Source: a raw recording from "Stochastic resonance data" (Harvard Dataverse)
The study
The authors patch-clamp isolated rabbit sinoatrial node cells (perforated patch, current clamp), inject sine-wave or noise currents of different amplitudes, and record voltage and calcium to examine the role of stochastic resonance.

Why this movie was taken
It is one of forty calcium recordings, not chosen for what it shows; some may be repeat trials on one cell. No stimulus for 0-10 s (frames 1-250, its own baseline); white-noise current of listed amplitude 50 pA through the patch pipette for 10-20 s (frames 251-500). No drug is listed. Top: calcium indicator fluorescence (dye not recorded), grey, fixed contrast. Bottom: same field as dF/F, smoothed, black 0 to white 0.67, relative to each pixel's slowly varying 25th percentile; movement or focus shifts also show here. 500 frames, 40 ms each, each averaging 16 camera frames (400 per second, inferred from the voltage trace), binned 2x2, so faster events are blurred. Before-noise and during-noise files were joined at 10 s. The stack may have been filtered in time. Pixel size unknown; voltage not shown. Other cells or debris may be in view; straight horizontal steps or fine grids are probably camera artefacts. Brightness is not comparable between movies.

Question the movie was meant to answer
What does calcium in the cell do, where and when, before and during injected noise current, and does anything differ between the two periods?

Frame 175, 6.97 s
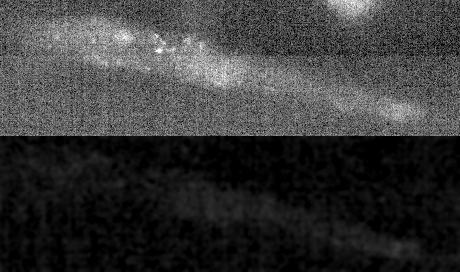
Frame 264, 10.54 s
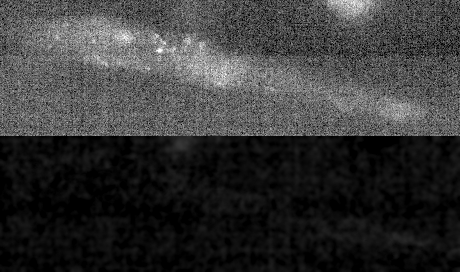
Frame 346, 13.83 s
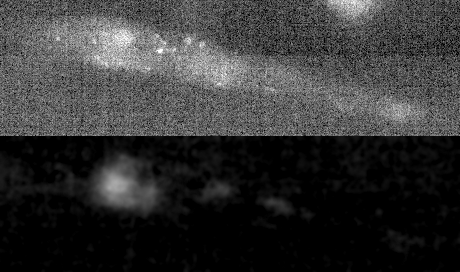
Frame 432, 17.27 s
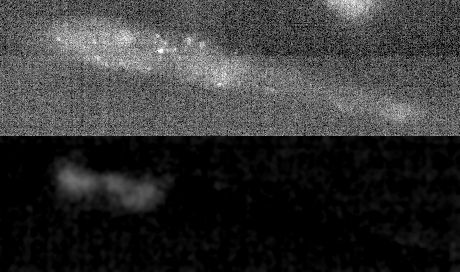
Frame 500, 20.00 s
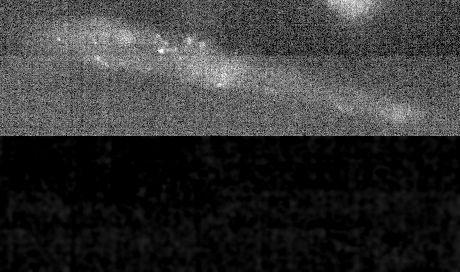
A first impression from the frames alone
A slow spell of several seconds, starting over 1 s after noise onset and fading while noise continues, with one fragmented beat. Seen: the kymograph spacing is regular through baseline, widens from about 11.1 s and recovers by about 17 s. The notes give cycles of about 0.355 s, then 0.41 s (12.3-14.7 s), then 0.38 s, then 0.355 s again. The beat near 11.9 s is a wide, dim band in which the broad half leads by about 0.09 s and peaks low. Established: zero-mean noise should act on voltage at once, whereas store load, sodium or slow gating change over seconds. Inference: the delay and recovery fit a slow intermediate or adaptation better than direct forcing. Spontaneous drift fits equally well from one trial.

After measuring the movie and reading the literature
Pacemaker cell slows briefly during injected current noise
In one trial, a very regularly beating rabbit heart pacemaker cell slowed by about 12% for a few seconds, starting about one second after a noisy current began and ending while the noise continued; the one other regularly beating cell examined did not show such a spell, and the cause is untested.

The tests that would settle the cause cannot be run here: the injected current, the voltage and a repeat trial in this cell are missing. What follows is one trial in one cell.

Seen: before noise the cell is a fast, very regular pacemaker, one whole-cell transient every 0.355 s with 2.5% variation. The first second of noise changes nothing. From 11.08 s the cycles lengthen to about 0.40 s; 9 of 10 intervals from 11 to 14.7 s exceed every baseline interval, then 4 of 7 up to 17.7 s. By 18 s the rate is back, with noise still on. Long cycles cluster more than shuffled order gives (p=0.0005) and more than baseline-sized wandering gives. Frame averaging, the file join and bleaching do not produce this: template timing of simulated beats stays within about 5 ms, and the rhythm runs through the join.

One beat of 55, at 11.87 s, is staggered. The broad half leads the tail by 82 ms, or 85 ms in the unprocessed grey panel, where no other beat exceeds 40 ms. Its low peak is less special: a beat at 19.46 s is nearly as low. Smaller leads in the broad half occur before noise, so it looks like an extreme early local release (inference).

Untested: why the cell slowed. The reader preferred a slow internal state to direct forcing. Clustering does argue against memoryless forcing, but slow swings in the current or chance drift fit as well. Against a repeatable effect, the only other regularly firing cell opened, 598, becomes irregular in noise but shows no clustered spell (0 of 1; p=0.51 and 0.69) and does not track this cell. Four irregular cells fire together at certain moments (joint p=0.002), hinting at a reused waveform, but the test was chosen after looking, weakens in subsets, and recording 618 does not follow those moments. No slow shift in diastolic brightness and no shrinking transients point to a depleted store.

The nearest known work is the source paper, which reports that noise makes fast-firing cells less rhythmic and slows some, and calls this consistent with inverse stochastic resonance. Its supplementary example could not be viewed. A second opened paper links spontaneous cycle variation in single cells to local release timing. What is left as new is a time course within one noise epoch, so the finding is a new case of a known kind and scores low. The voltage, the current waveform and repeated identical-noise and sham trials would decide it.

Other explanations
1. Spontaneous drift or patch instability, about 38%. For: single trial, delay, recovery during noise, no repeat in 598. Against: outside what baseline variance with AR memory gives, but a 10 s baseline cannot exclude rare excursions. 
2. Slow cellular intermediate or adaptation, about 24%. For: 1.1 s delay, serial correlation, gradual recovery. Against: no slow shift in diastolic brightness; the largest transients (0.46-0.51, 13.4-14.7 s) fall within the spell, so no depleted store is visible. Longer intervals go weakly with larger transients both before (r=0.37) and during noise (r=0.32). 
3. Memoryless white forcing alone, about 3%: intervals too clustered. It could still explain the single staggered beat. 
4. Imaging artefact, about 2% for the slow spell.

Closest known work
Nearest, opened: PMC13174630 (source paper). Same preparation and current; dysrhythmia of fast-firing cells and slowing of some. Left as new: only the within-epoch time course in one trial. 
PMC3695077 (opened in part): in single rabbit SAN cells cycle length varies spontaneously with timing and synchrony of local calcium releases. Same: release timing linked to cycle length. Differs: no injected noise, data limited to about 10 s, no several-second slow spell in the passages read. 
PMC4991839 and PMC3403383 (abstracts only): inverse stochastic resonance in Purkinje cells and models; neurons. 
PMC3923067 (abstract only): cycle-length restitution theory in a mouse SAN cell model.

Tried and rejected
Withdrawn after a further test: that 598 repeats the delayed slowing. Its long intervals are not clustered (p=0.51 and 0.69), and the window means given by a check were inflated by small beats left out. Withdrawn: that about half of the alternation after 14.7 s is sampling; that holds for half-rise timing only. 
Rejected as causes of the spell: frame averaging (simulated template intervals within about 5 ms of truth, mean unbiased; half-rise within about 9 ms), the join at 10 s (rhythm continuous: 0.363 and 0.359 s), duplicate frames (none) and bleaching (about 4% smooth drift), dF/F processing (same staggered beat in the grey panel). Cell movement was not separately measured; it could alter amplitudes more readily than beat times. 
Shuffled order as an explanation: rejected. First other-movie script failed on a quiescent cell and was rerun. Searches for delayed, self-ending slowing under noise found nothing closer.

